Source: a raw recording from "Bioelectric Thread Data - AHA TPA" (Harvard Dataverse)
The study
The authors make fibrin threads seeded with human iPSC-derived cardiomyocytes (WTC-GCaMP6f line), meant to carry excitation between pieces of heart tissue. Here one isolated, perfused healthy rat heart received three such sutures in turn and was imaged repeatedly, so its recordings are not independent samples.

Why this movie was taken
It is one of a collection made to test delivering threads by suturing. It shows the left ventricle with suture 2 in place; no stimuli are on the trigger channel. Another unpaced suture 2 recording was logged after "StopPump"; this caption has no such note. Four panels show one field: raw grey left, change right (black-purple-orange-pale yellow). Top: long-wavelength camera, -dF/F 0-2.5%, bright = depolarised (di-4-ANEPPS, RH237), strongly affected by motion. Bottom: green camera, dF/F 0-10%, square-root scale; it also picks up heart voltage, while GCaMP6f calcium can come only from human cells. Camera order is inferred. Whole recording, 0-8.19 s, 512 frames of 16 ms, each averaged from 2 ms frames. Running baselines (0.4 s top, 1.2 s bottom) hide slow changes. Motion is uncorrected; contraction blocker use and pixel size are unknown.

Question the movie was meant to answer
Without pacing, what activity, if any, appears in the heart and along the sutured thread, and can it be told from movement?

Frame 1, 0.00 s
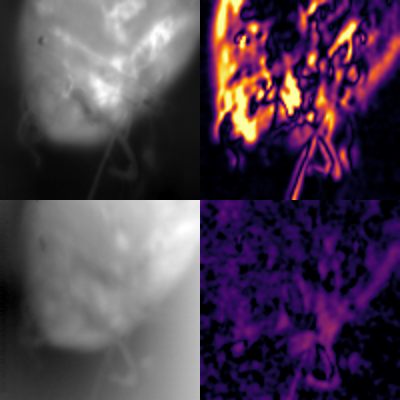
The left ventricle of an isolated rat heart, perfused through its coronary arteries, carries a fibrin suture seeded with human iPSC-derived cardiomyocytes. With no pacing, any beat must start within the preparation. Normally the sinus node fires, the conduction system and gap junctions spread depolarisation through the ventricle, and calcium entry triggers calcium release and contraction. An injured or poorly perfused ventricle can also fire ectopically, and the human cells may beat on their own. The test is whether the ventricle and thread are active, and whether the thread's activity follows the heart's, without mistaking movement for voltage.

At this moment the ventricle is probably displaced rather than excited, because the green signal shows no ventricle-wide rise. The dye signal is strong along one ventricular flank but broken into saturated patches beside dark gaps, unlike a smooth activation front. Thin strands hanging free of the tissue, probably suture tails, show paired bright edges around a dark core, as expected when a strand shifts sideways. The green signal is weak, strongest where the strands leave the ventricle, and it also outlines their loop, which fits movement. This single frame cannot establish depolarisation of the ventricle or calcium release in the human cells.

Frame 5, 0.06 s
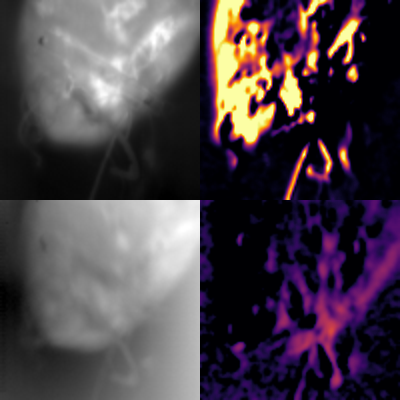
The heart is moving bodily without being excited, and displacement explains nearly all of this change. Within about 30 ms the dye signal on the already bright flank strengthens while that on the opposite flank disappears, and the green signal does the reverse. Because the dye display is inverted, both cameras are losing light on the first flank and gaining it on the other. Depolarisation should instead lower the long-wavelength light and raise the green, so this shared change fits tissue shifting toward the second flank. The free strands shift the same way, and roughly twice as far as the heart wall, so the preparation is probably swinging or rotating about its base as a whole rather than shortening. Contraction or relaxation could help drive such a swing, but the frames do not show that it does.

The second flank showed a voltage-like pairing at the start, but its dye signal fades while its green keeps growing, and green in the central wall stays flat throughout. A fading action potential is therefore unlikely. Green brightening at the strand exit continues along that flank, so it does not single out human-cell calcium.

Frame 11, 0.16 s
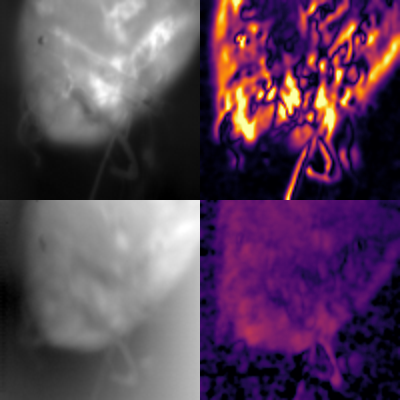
The ventricle fires an unpaced beat while the whole heart is already swinging. The earlier shift reached its far point at about 0.08–0.10 s and reversed, so the heart and strands were moving back toward the first flank some 60 ms before any depolarisation showed. That movement cannot have been started by this beat. Green on the first flank begins to creep up with the shift at 0.14 s, but the central wall stays flat until 0.16 s, when green jumps severalfold within one 16 ms frame across almost the whole ventricle, strongest near the apex. Movement at the same speed had left the central wall unchanged just before, so depolarisation explains the jump better than displacement. In working myocardium, sodium-channel opening and gap junctions spread activation this quickly.

The dye signal agrees only partly: it strengthens at the apex, near the strand exit and along the second flank, but weakens on the first. The second flank was already brightening as the heart shifted, so much of its change is movement. The origin and direction of spread are unresolved at this frame rate. The free loop shows no comparable green rise, so human-cell calcium release is not evident there.

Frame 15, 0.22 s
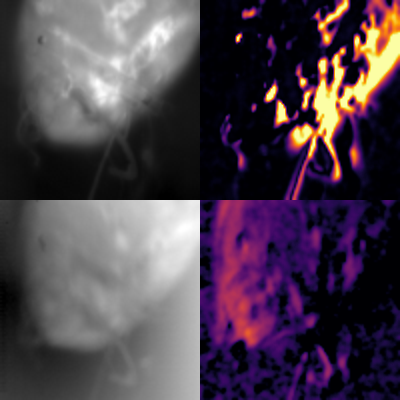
The ventricle repolarises while the whole heart continues its swing toward the first flank. Green peaks across nearly the whole ventricle at about 0.18 s, and in the central wall, away from moving edges, it falls by nearly half in the next frame and is mostly gone by 0.22 s. That fits the brief action potential of rat ventricle, in which potassium currents soon outlast the inward ones. On the second flank green disappears, whereas on the first it persists. Over the same interval the inverted dye signal saturates on the second flank and fades on the first, so both cameras are losing light on one side and gaining it on the other: the 0.06 s pattern reversed. The free strands agree, with their trailing edges now on the opposite side.

Contraction may add to this movement, since calcium entry and release should produce force a few tens of milliseconds after excitation. But the swing began before the depolarisation and carries the strands farther than the wall, so systole alone does not explain it. The second-flank dye rise at 0.16 s was therefore probably movement in large part. The loop shows only shifting edges, so human-cell calcium remains undemonstrated.

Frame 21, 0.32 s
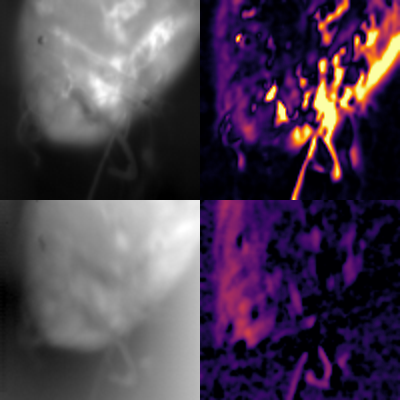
The ventricle is electrically recovered while the heart turns at the far end of its swing and starts back, rather than firing again. The strands reach their farthest point at about 0.27–0.29 s and are returning by 0.32 s, smoothly, as a swinging preparation would; a held contraction is not needed to explain the pause. Green in the central wall is back near rest, so the remnant on the first flank, which peaks with the displacement and declines as the heart returns, is mostly movement. It outlasts the action potential usual in rat ventricle (tens of milliseconds, longer when cool), although slow local repolarisation cannot be fully excluded.

A smooth dye signal spreads over the first flank and apex from 0.30 s, which could suggest depolarisation. But the green signal does not rise with it, unlike at 0.16 s, and the second flank weakens at the same time; the returning wall and a shifting short baseline fit better.

The strand and loop stay green-bright, but mostly just beside their dye-bright edges. A straight strand and a loop showing the same offset suggests movement, not human-cell calcium release.

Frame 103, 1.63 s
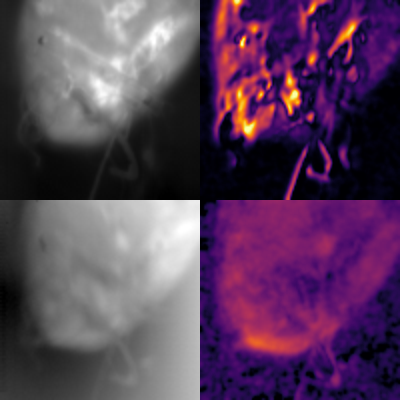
The ventricle sustains a regular unpaced rhythm. Since the beat at 0.18 s it has depolarised at about 0.54, 0.90, 1.27 and now 1.63 s, each a ventricle-wide green jump lasting only a few frames, spaced 0.35–0.37 s. That is about 165 beats per minute, slow beside the roughly 310 reported for control spontaneously beating isolated rat hearts (PMC3953749). A cool or depressed sinus node, or a subsidiary or ectopic pacemaker, could set it; the dye itself can alter heart rate (PMC10952556).

Movement keeps a looser schedule. The strands were in mid-swing when the ventricle fired at 0.54 s, but near one end of their swing at 0.90 and 1.27 s and just past it now, and around 0.7–1.1 s the swing took longer while the excitation came on time. So the electrical rhythm cannot be read from the strands.

During the present rise the strands have barely left their turning point, strengthening the case for voltage over movement. Dye brightening on the second flank and apex appears together with the green jump, as depolarisation predicts for two cameras that read opposite light changes. The apex rim was already somewhat green-bright at rest, so its maximum does not mark where the beat began. The thread shows no separate calcium rise.

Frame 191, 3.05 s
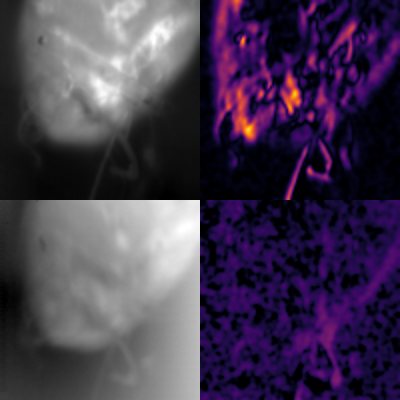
The ventricle is resting between beats, late in the cycle, with the same unpaced rhythm continuing. It has depolarised at about 2.00, 2.37 and 2.74 s, and this frame falls about 0.3 s after the last. Compared with 1.63 s, the heart and strands hold a position at the same end of the swing but the ventricle-wide green signal is absent, so position alone does not produce it. That strengthens the case for depolarisation, with this frame showing the repolarised state. Excitations since 0.18 s fit one interval of 0.36 s, suggesting one stable pacemaker, though its site remains unknown.

The movement was less constant. The heart and strands slipped together toward the base at about 1.9–2.1 s, and the sideways swings afterwards grew by more than half, yet the excitations came on time. A mechanical disturbance probably enlarged the swing; a stronger heartbeat need not be invoked.

The second flank's dye signal is brightening slowly here with no green rise, as it does whenever the heart starts to swing back. Only a dye change that jumps together with green, as at 1.63 s, counts for voltage.

The strand exit and loop keep a faint green signal through rest, probably residual displacement; no separate human-cell calcium transient is evident.

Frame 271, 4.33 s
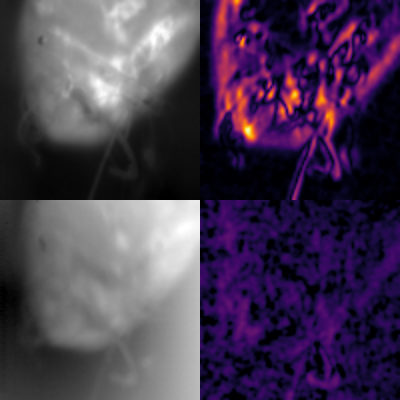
The ventricle has finished another unpaced beat and is electrically at rest while the heart swings back toward the second flank. Since 3.05 s it has depolarised at about 3.09, 3.46, 3.81 and 4.18 s. The last comes 4.0 s after the one at 0.18 s, which fits eleven cycles of 0.36 s, so a steady pacemaker has probably kept driving the heart.

Movement has slipped against this rhythm. In the first seconds the ventricle fired before or during the early swing toward the first flank; at 3.46, 3.81 and 4.18 s most of that swing was already over. Excitation therefore does not simply launch it, and contraction can be only part of the cause. The swing was also weak near 3.5 s, when the green jump was full-sized.

This beat separates voltage from movement well as the signal fades. Between 4.21 and 4.25 s the ventricle and strands hold nearly the same displaced position, yet green in the central wall halves. Repolarisation explains that loss, probably as potassium channels outlast the inward currents. The onset is less clean on the first flank, which brightens with the shift from before 4.14 s, but the central wall rises abruptly at 4.17–4.18 s.

The dye pattern is mixed, from movement, a shifting baseline or both. The loop's green stays offset from its dye edge, so the human cells still show no independent calcium release.

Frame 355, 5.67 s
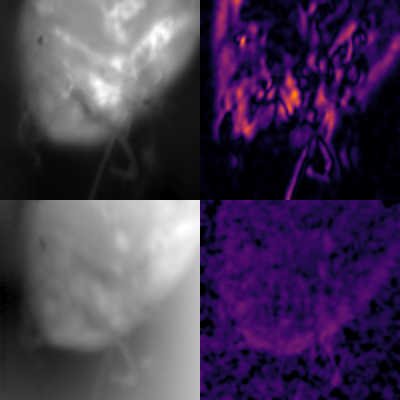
The ventricle has just fired another unpaced beat and is already repolarising. It has depolarised at about 4.55, 4.90, 5.26 and 5.62 s, keeping its 0.36 s interval. At 5.61–5.62 s the strands are motionless at a turning point of their swing, yet within one frame green jumps across the ventricle and the dye signal brightens on both flanks, the central wall and the apex. Because the cameras read opposite light changes, this paired rise is strong evidence for depolarisation. By 5.67 s green is much weaker, though the heart has moved only slightly, as expected of a brief rat action potential. The dye signal returning on the second flank is probably movement, since it grows as the green fades.

The swing meanwhile ran faster than the heartbeat: its turning points near the first flank came only 0.26–0.27 s apart between about 4.9 and 5.4 s. At 4.90 s the ventricle fired at the end of a swing toward the first flank; at 5.26 s, while the strands were heading the opposite way. Four swings ended between 4.6 and 5.8 s against three excitations over the same span, so swings are not beats. The movement beginning near 5.35 s lacks its own green rise because the ventricle had fired about 0.1 s earlier.

The strands show no independent calcium release.

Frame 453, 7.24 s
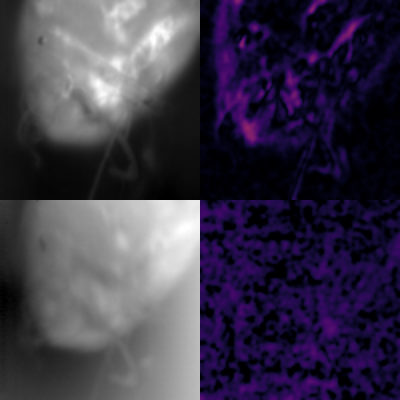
The ventricle keeps firing at full strength while the swing of the heart dies down, which separates voltage from movement more clearly than any cycle so far. It has depolarised at about 5.99, 6.34, 6.71 and 7.07 s, still 0.36 s apart. Over the same time the strands' swing fell to about a third of its size, yet the ventricle-wide green jumps hardly changed. From near rest at 7.05 s, green jumps across the ventricle in one frame, while a smooth dye signal fills the second flank and upper wall, which had just been blank. Because the cameras read opposite light changes, this paired rise fits depolarisation better than displacement or a baseline shift in one camera.

Green has largely faded in the central wall by 7.11 s, consistent with rapid repolarisation. With the larger swing nearly gone, a small displacement starts just after this excitation, peaks at about 7.16–7.19 s and is reversing by 7.24 s. That order and delay fit contraction, so this may be the beat's own mechanical share.

At 7.07 s, green is much weaker along a band matching the bright oblique streak in the dye image. The green camera's own background is only modestly brighter there, too little to account for so large a loss by dilution, so surface fat or other non-muscle or poorly excitable tissue is more likely. The free loop shows no separate human-cell calcium rise.

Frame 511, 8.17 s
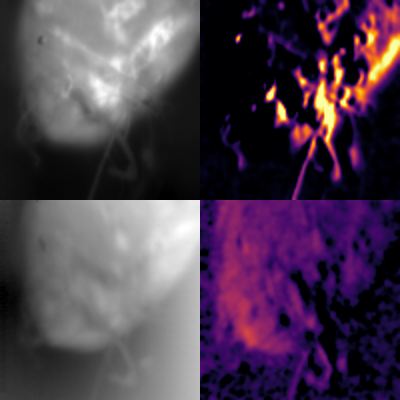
The ventricle ends the recording in another unpaced beat, already starting to repolarise. It has depolarised at about 7.43, 7.79 and 8.15 s, so the 0.36 s interval holds to the end. Between 7.85 and 8.17 s the wall and strands hold similar displaced positions, yet green is stronger and broader now. Displacement alone cannot explain that; membrane depolarisation, now fading first from the second flank, adds to it.

The swing has grown again since 7.24 s, with no matching change in the size of the green jumps. Heart and strands were already moving from about 8.03 s, some 0.1 s before the ventricle-wide rise at 8.14–8.15 s, so this excitation did not start that movement. Passive swinging of the heart is the simplest reading; atrial contraction tugging on the ventricle is possible but is not shown here.

The loop's green swaps edges as the heart moves, so the thread's human cells show no calcium release distinguishable from movement.

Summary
The perfused rat ventricle fired 23 times without pacing, and very regularly: ventricle-wide green jumps come every 0.362 s (about 166 per minute) from 0.18 to 8.15 s, with scatter smaller than one frame and none missing. Each rises within a frame or two and, in the central wall, falls by half in roughly 25 ms and is largely gone by about 50 ms, which fits sodium-channel and gap-junction spread followed by the rapid repolarisation of rat ventricle. Activation looks almost simultaneous across the view; the second flank probably lags by a few milliseconds, and no origin is resolved.

Movement followed another schedule. The strands swing sideways with spacing from about 0.19 to 0.42 s, largest near 0.3 s and smallest near 6.7–7.1 s, while the size of the green jumps hardly changed. The shift grows from base to apex and is largest in the strands, so the heart mainly swings or rotates as a whole. Only about 40% of the swing's variance repeats with the heartbeat, so contraction probably drives part of it but does not set its timing. After the swing faded, the small displacement following the 7.07 s beat fits contraction best.

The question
For the heart, yes: unpaced electrical activity is present and can be told from movement. The green jumps keep one interval while falling at very different points of the swing: mid-swing at 0.54 s, near the end of the swing toward the first flank at 4.90 s, at the opposite turning point at 5.62 s, and with almost no swing at 7.07 s. At 5.62 and 7.07 s the dye camera also changes in the direction expected for depolarisation. The dye camera alone cannot show it, since its bright patches at 0.22 and 8.17 s mostly follow displacement. One excitation does not equal one movement.

For the thread, no activity separable from movement appears. The free loop brightens slightly with each beat, but the bath beside it does too, as light scattered from the heart would. A calcium-like rise of about 0.7% in the loop should have been detectable, and none stood out; human cells beating on their own on such microthreads would be expected at about 1 Hz (PMC6004416). Calcium release inside the wall is not excluded, because heart voltage shares the green channel there. Conduction along the thread was not shown.

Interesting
1. A steady heartbeat under an irregular swing. Movement spacing varies about twofold and its size severalfold while excitation stays regular, so a movement trace here would falsely suggest arrhythmia. Very sure of the mismatch; less sure of its cause. A natural swing of the hanging heart, partly driven by the beat, is likely. In the sister recording logged after "StopPump", the heart fired every 0.37 s but swung mainly every 0.30 s, so pump pulses alone are an unlikely cause if the pump was off. Test by steadying the apex, with motion tracking and a pump-timing record.

2. A slow rate. About 166 per minute is roughly half that of control isolated rat hearts in another study (about 310; PMC3953749). The before-suture recording ran at about 220 and the suture 1 recording at about 150, so the rate fell before suture 2. Cooling, dye effects on the pacemaker (PMC10952556), atrioventricular block or a subsidiary pacemaker could explain it. Sure of the rates, unsure of the cause. Test with atrial and ventricular electrograms and a temperature record.

3. A weak-signal oblique band. The green jump drops by about two thirds along a band matching a bright streak in the dye image, on every beat on average and again in the sister recording. Green background is only about a fifth brighter there, too little for dilution alone. Fat or other non-muscle is likely; scar or suture injury remains possible. Moderately sure. Test by mapping the same view before suturing, then histology.

